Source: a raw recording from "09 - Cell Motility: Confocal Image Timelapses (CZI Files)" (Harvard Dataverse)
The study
Live cells carrying a constitutive red reporter were imaged hourly in hydrogels (3D culture inferred) under three conditions: Control, Stiff and CondMed (inferred: untreated, stiffened gel, conditioned medium). Each had three gels with three fields per gel, in four sessions. Species, cell type, gel composition, the meaning of hour 0, and treatment timing and dose are not stated.

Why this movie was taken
It is one of many recordings made to track cell motility, not chosen for any event: Control, gel 3, field 2, last session. There are 10 frames, 1 h apart, labelled hours 65-74 (file clocks suggest up to 1 h earlier). Both panels show the same 639 µm field (1.07 µm/pixel; 10x/0.30 confocal). Left, grey: red reporter, maximum projection of 27 planes (nominal step 5.67 µm), so depth is lost. Right: the same signal in red over brightfield (middle plane only), used to track gel drift. Fluorescence is lightly smoothed and the brightest parts saturate. Drift in xy and focus is uncorrected: motion shared by the whole field is gel or stage drift, and cells may brighten or fade by changing depth. Lack of red does not mean lack of reporter. Large round outlines are unidentified.

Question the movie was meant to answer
Do cells in the control hydrogel move or change shape over these hours, beyond any drift of the gel, and if so how?

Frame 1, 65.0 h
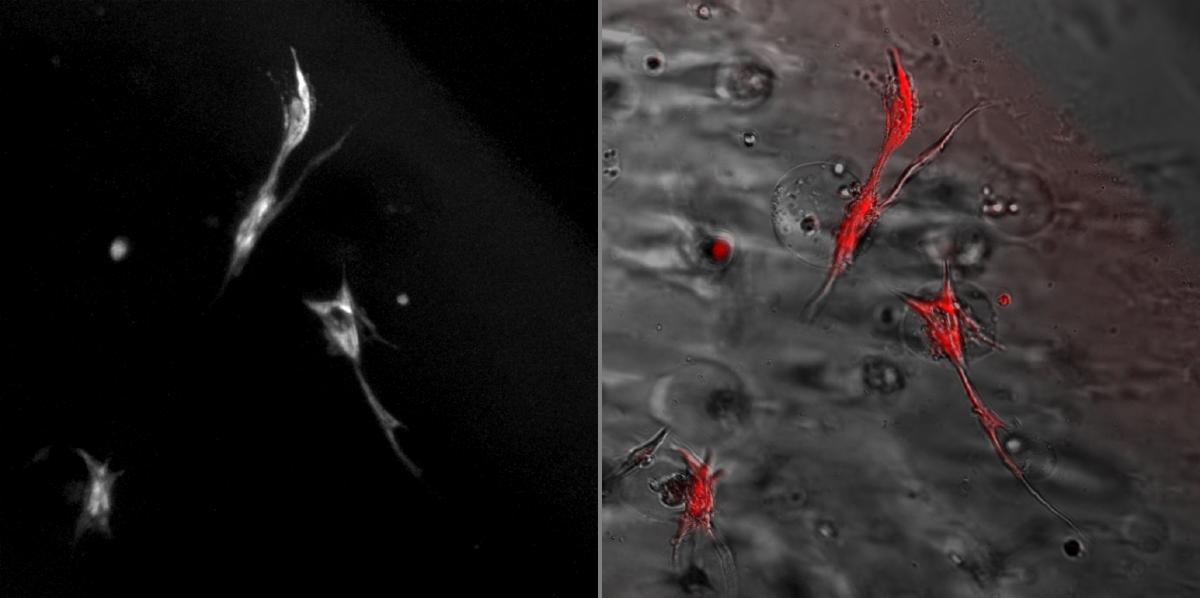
These are reporter-expressing cells, probably embedded in a three-dimensional hydrogel. In such gels, cells generally advance by extending actin- and microtubule-supported protrusions, gripping the matrix through adhesions and pulling with actomyosin, while squeezing through or degrading the network. The reporter fills out cell shape but does not show adhesion, force or matrix cleavage. The control condition tests how much cells remodel and travel without stiffening or conditioned medium, provided gel drift is separated from cell movement.

By 65 h, several cells are well spread and mesenchymal-like, so they have evidently found or made room to extend. Near the field's centre, two reporter-rich bodies joined by a narrow bridge span roughly 270 µm; they may be two touching cells or one elongated cell, and the lower body sends out a long side branch. The neighbouring cell has a pointed, multipolar body and a tail that brightfield traces well beyond its bright fluorescence, probably because the tip is too thin to register. A compact stellate cell has several short arms, suggesting traction in several directions, beside a spindle with little detectable reporter. Two small round reporter-positive bodies could be unspread cells, dying cells or fragments. Polarity is visible, but one frame cannot establish migration.

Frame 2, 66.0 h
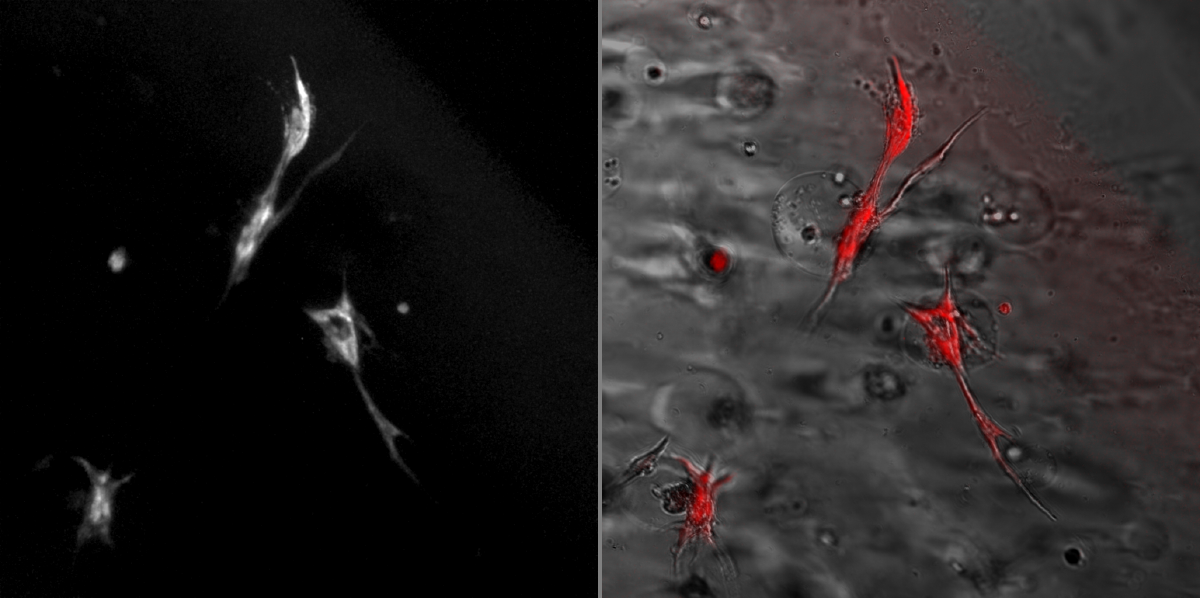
The cells are remodelling their protrusions while their bodies stay largely in place. The whole field shifts by roughly 10 µm, carrying cells and gel particles together, so most of the apparent travel is drift. Beyond it, the multipolar cell's long thin tail appears to shorten by about 35-40 µm: its brightfield tip draws back along the same path, while the thicker, reporter-filled part near the fork holds its place. This suggests loss of distal adhesion followed by actomyosin shortening, although a tip tilting out of the single brightfield plane could look similar. Reporter also drains from the end of a thin process on this cell's flank, by about 20 µm, although brightfield still traces the process.

The stellate cell pushes its side arm out by roughly 10 µm while keeping its curved upper arm, probably a redistribution of traction as it probes the gel. The paired bodies and their bridge keep their shape. Brightfield shows the side branch already long, its end now straighter, and reporter reaches some 10-20 µm further into its tip, so cytoplasm is probably filling an existing arm. The round reporter-positive bodies stay unspread and move with the gel. Net migration is not yet evident.

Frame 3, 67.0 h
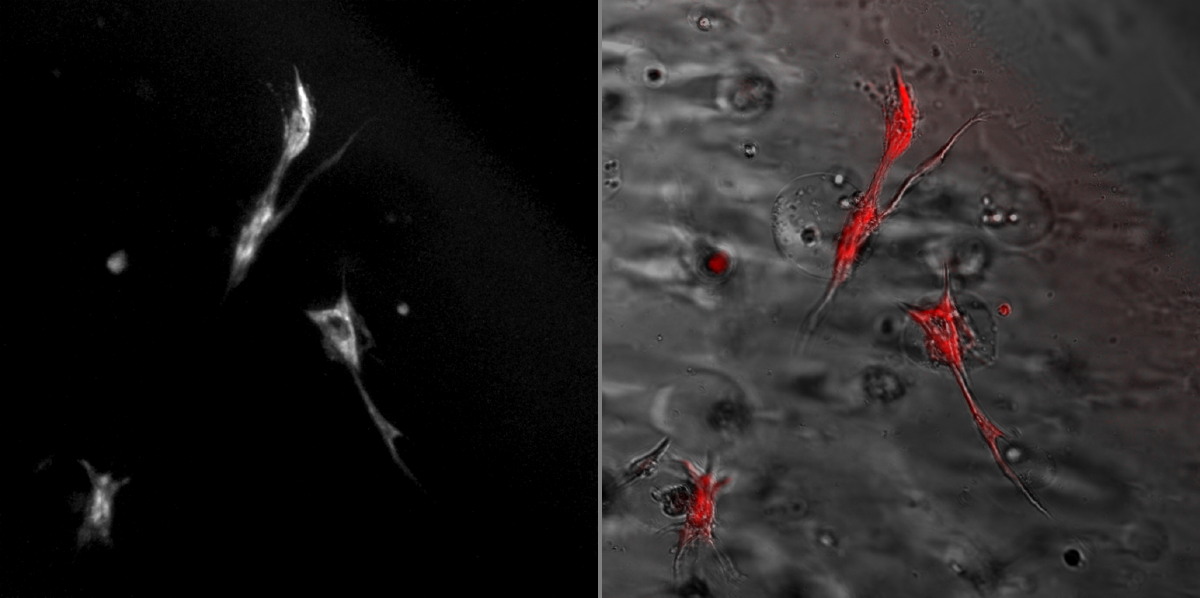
The gel barely drifts over this hour, so small shape changes can be credited to the cells, which are adjusting their tips while their bodies stay put. The upper of the paired bodies draws in its pointed free end by roughly 10 µm, while the bridge and the base of that body hold position. This fits local release of the tip and actomyosin contraction, rather than movement of the whole body. In brightfield, a faint thread below the lower body may reach further, but the fluorescence does not confirm an extension. The side branch keeps its length and gains reporter toward its end, so cytoplasm is probably still entering it even as its tip bends over, perhaps because its grip on the matrix has changed.

The multipolar cell's tail shortens by only a few micrometres, so the larger withdrawal of the previous hour has slowed, probably because remaining adhesions resist further pulling. The dark oval in its body is probably the nucleus, and it stays in place. The stellate cell starts to draw in its curved upper arm, by about 7 µm, and its side arm withdraws slightly, so it is giving up reach on two fronts. There is still no net migration.

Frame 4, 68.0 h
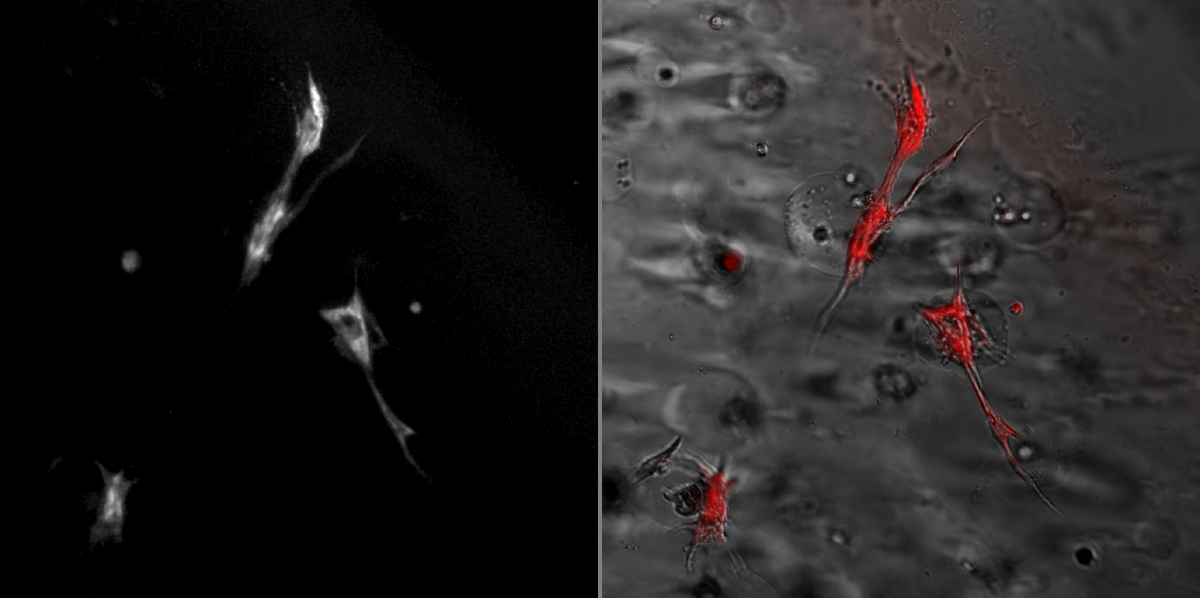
The lower paired cell is now withdrawing its side branch, while the cell bodies stay anchored in the gel. The gel carries everything sideways by about 13 µm, as the round bodies and particles show. The branch tip barely follows, and after drift correction it ends roughly 15-20 µm nearer its cell in both the reporter and brightfield. The bent end seen at 67 h is gone and the branch is straighter, which supports the earlier guess that its distal grip was changing. Probably the tip adhesions let go and actomyosin tension pulled the shaft taut, although a slight tilt in depth could add to the shortening.

The multipolar cell's tail now holds its length, so its retraction has stalled, presumably on remaining adhesions. The upper paired body also stops shortening. The stellate cell is withdrawing too: its curved upper arm and its side arm each end about 6 µm nearer the body in the reporter, and the upper arm thins. The whole field dims slightly this hour, but both arms shorten even when that is allowed for. Protrusions are thus retracting at different times and in different cells, still without net migration.

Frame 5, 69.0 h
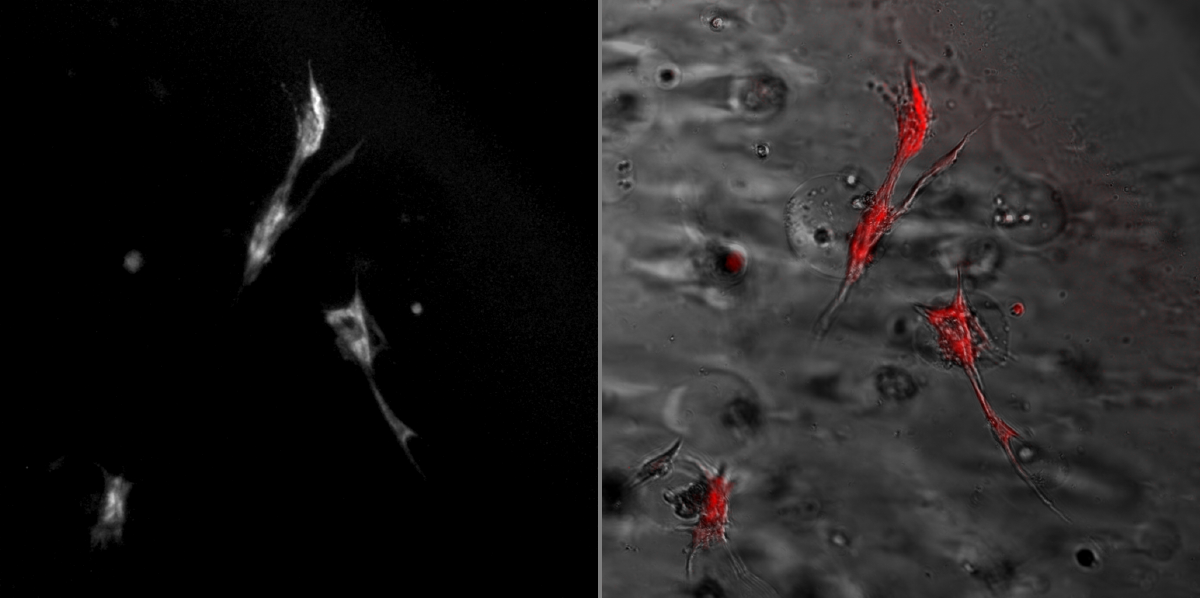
The lower paired cell is still reeling in its side branch, while the cell bodies keep their places in the gel. The gel itself drifts by only about 2 µm, yet the branch tip moves roughly 10-15 µm toward its cell, in both the reporter and brightfield. Retraction therefore spans two intervals, which makes a one-off tilt in depth less likely and favours progressive loss of distal adhesion under actomyosin tension. The branch base stays put, so the cell is shortening an arm rather than moving along it.

The stellate cell continues the same way, its upper arm shortening by a further 9 µm to a faint stub and its side arm by about 6 µm. Arms on separate cells are thus being lost together, although an arm tipping out of the imaged depth is not excluded. The multipolar cell's left arm also becomes shorter and blunter by a few micrometres. Reporter fades from the far part of its tail, whose brightfield outline keeps its reach; cytoplasm may be draining back, though the field is also slightly dimmer. The lower paired cell's reporter-poor tail looks a little blunter, perhaps through focus. The upper body's free end advances by a few micrometres at most. The round bodies remain unspread, and there is still no net migration.

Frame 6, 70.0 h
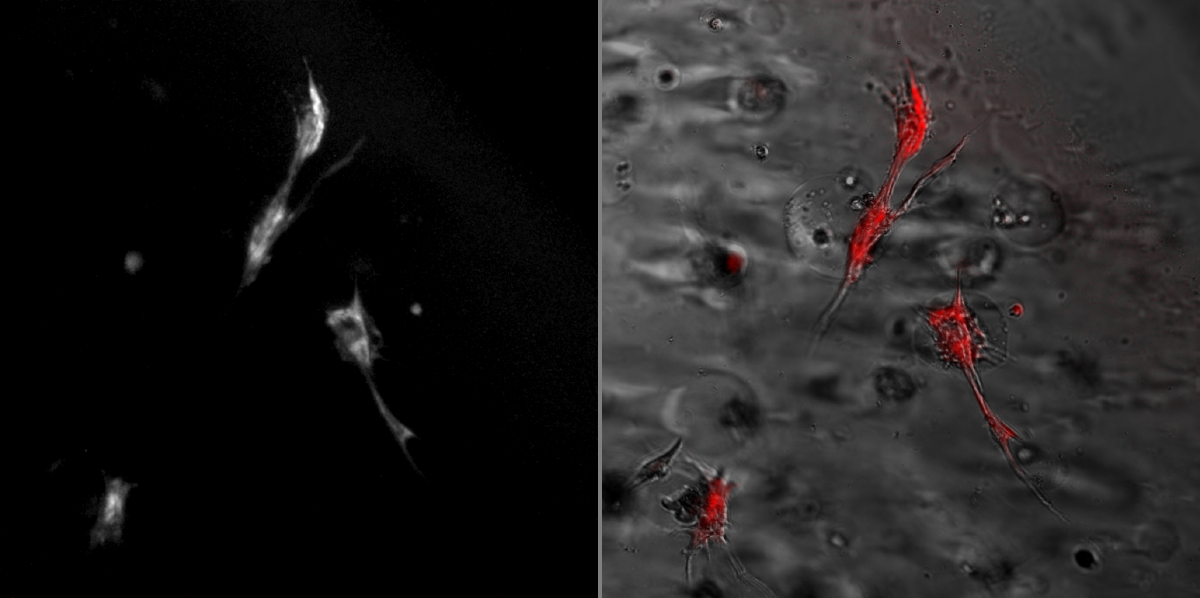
The multipolar cell is pulling in its left arm and rounding up on that side while its long tail stays anchored. The gel drifts by only about 1-2 µm, yet the arm, a sharp point two hours ago, now ends in a blunt lobe roughly 7 µm nearer the body than at 68 h, and the lower flank looks more ruffled or knobbly. The body therefore probably looks rounder because the arm's cytoplasm has been taken back as its tip let go; a slight tilt could also contribute. Its tail shortens by perhaps 5 µm at most. The stellate cell has almost lost its upper arm, which shortens by about 7 µm more.

The lower paired cell's side branch loses roughly 10-15 µm at its tip in brightfield, but its reporter-filled part barely moves, and a faint thread runs on from the end along the old path. Any further retraction is therefore confined to the thin end, or that end is leaving focus. At the opposite pole, the tail tapers into a faint thread reaching about 15 µm beyond the blunt end seen at 69 h, so the shortening suggested then was either brief or a focus effect. The upper body's free tip advances about 5 µm as a thin point, and there is still no net migration.

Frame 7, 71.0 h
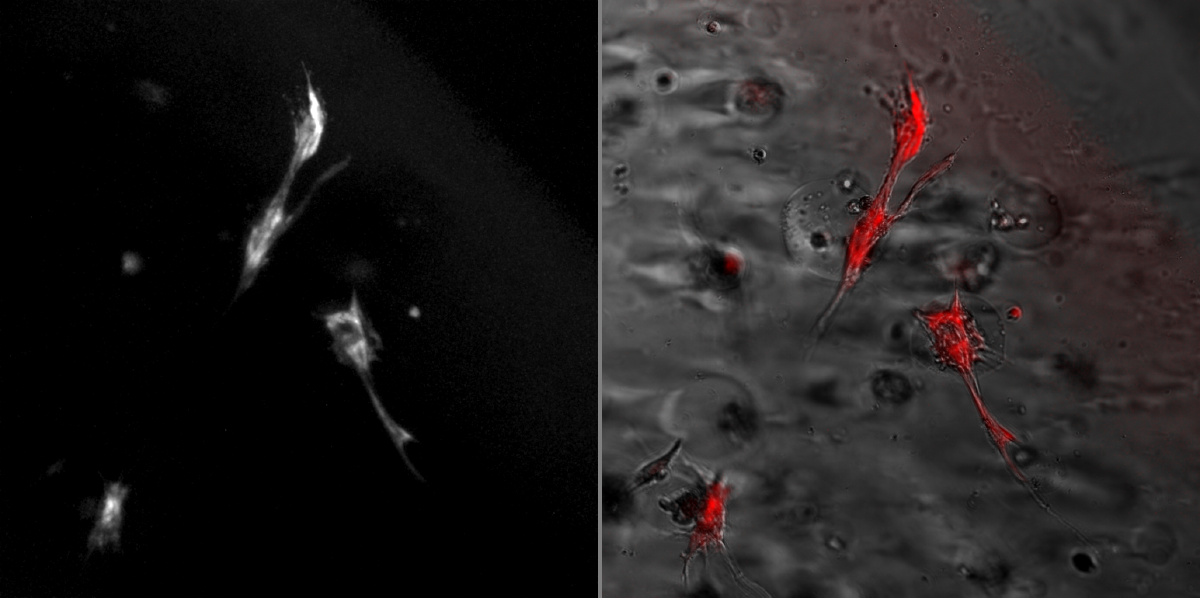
The lower paired cell resumes pulling in its side branch and leaves a beaded thread behind. Gel drift is only about 4 µm, yet the reporter-filled branch ends roughly 20 µm nearer its cell, and brightfield shows small beads strung along the path it has vacated. Reporter brightens across the whole field this hour, which should make a branch look longer, so this shortening is true retraction. The thread is probably a retraction fibre, still attached to the matrix while the shaft contracts, presumably under actomyosin tension. In other migrating cells such fibres can carry vesicles about 2 µm across [PMC9786993], but nothing here identifies the beads.

The multipolar cell's upper spike shortens by about 10 µm, with its nucleus-like oval in place. Beyond its tail, a faint brightfield thread now reaches perhaps 30 µm past the former tip, and reporter can be followed further into the tail. Regrowth is possible but weakly supported: the focal plane is shifting through the gel and the field has brightened, so an existing fibre could simply have become visible. Diffuse reporter newly seen above this cell and elsewhere, and along the lower paired cell's tail, fits the same change. The stellate cell's upper arm is nearly gone. No body shows net migration.

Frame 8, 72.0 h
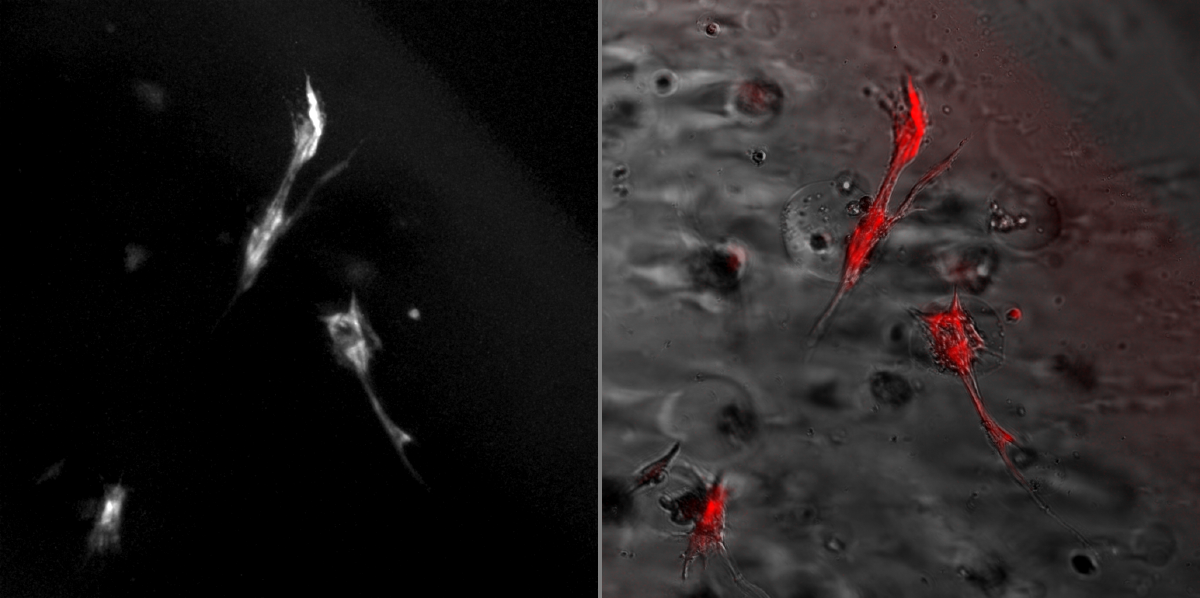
The lower paired cell briefly sends cytoplasm back along the path its side branch had vacated. With the gel drifting only about 2 µm, reporter now reaches roughly 15-25 µm beyond the blunt end seen at 71 h, and the brightfield process is thicker there. It follows the beaded thread already present at 71 h, so the cell is probably refilling a retained fibre or track, perhaps aided by actin polymerisation, rather than building a new protrusion. The thicker shaft behind it stays within a few micrometres of its earlier position. Reporter becomes visible along the thread at the opposite pole too, but brightfield shows that tail little changed and the field is brightening, so extension there is not established.

The upper body's free end pulls back by about 8 µm, and its brightest strand reaches closer to the tip, probably as cytoplasm gathers. The multipolar cell's spike stops shortening; its tail keeps about the same reporter length and its faint thread persists. The stellate cell's bright core is tilting away from the side where its upper arm was, as expected if tension there has been lost. The spindle beside it shows its faint reporter more clearly as the field brightens, whereas the larger round body dims and loses its compact outline, probably by leaving the imaged depth. There is still no net migration.

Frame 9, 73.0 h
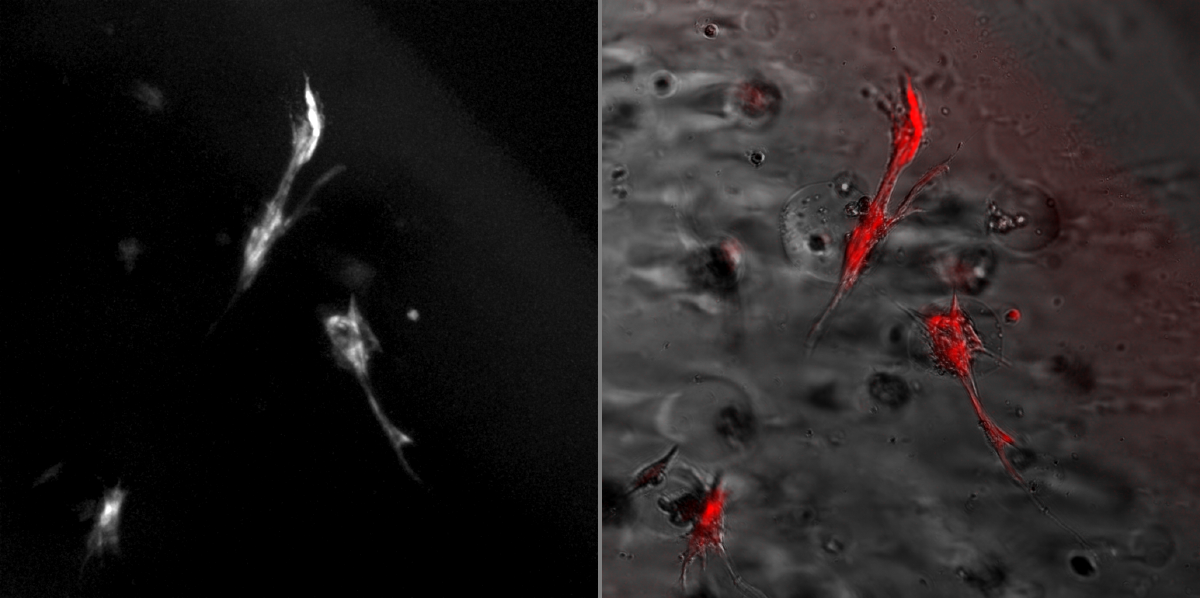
The lower paired cell pulls cytoplasm back out of the side branch, while its body stays anchored. With the gel drifting only 1-2 µm, the branch's reporter-filled end ends roughly 30 µm nearer the cell and is blunt again, although the field is no dimmer. A thin brightfield thread with one distinct bead still runs along the former path. This resembles a retraction fibre held by remaining distal adhesions as actomyosin shortens the shaft, so the refilling at 72 h was short-lived. A short prong beside the branch base now carries reporter for roughly 25 µm, so the cell extends or fills one process as it empties another. At the opposite pole, the tail keeps its length.

The multipolar cell's fine processes on both flanks each appear 10-25 µm longer in brightfield, but reporter does not clearly follow and the focal plane is still shifting, so real extension is uncertain. Its tail and the faint thread beyond it show no clear change. The upper body's free tip holds. The stellate cell's bright core tilts slightly further, with a thin lower process more visible, and no body migrates.

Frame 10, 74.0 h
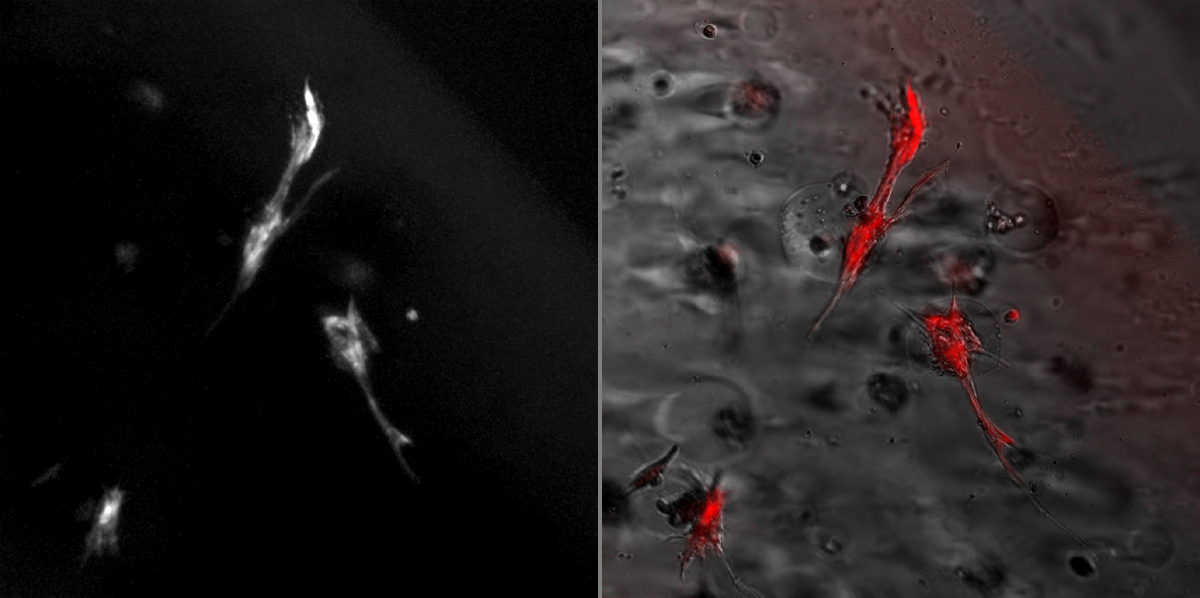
The lower paired cell has stopped withdrawing its side branch and is trimming finer processes. With the gel drifting only about 1 µm, the reporter-filled shaft holds its length. The beaded thread beyond it keeps its distal bead in place, supporting a retraction fibre whose remaining adhesions now balance actomyosin pull. A short prong beside the branch base shrinks or folds toward the shaft. At the opposite pole, the faint brightfield tip ends roughly 15 µm closer, but the reporter holds, so only the thinnest end has withdrawn or left focus.

The upper body's free tip draws in by perhaps 5-8 µm. The multipolar cell keeps its flank process facing the paired cells, and its tail and body hold. The stellate cell stays narrow, with its upper arm gone.

Over the nine hours, these control cells change shape clearly beyond drift, mainly by withdrawing arms: the lower paired cell's side branch, the stellate cell's upper arm, and the multipolar cell's left arm and tail. The spread cells' bodies end within about 2-4 µm of where they started relative to the gel, so none clearly migrates, probably because other adhesions or the surrounding network hold it.

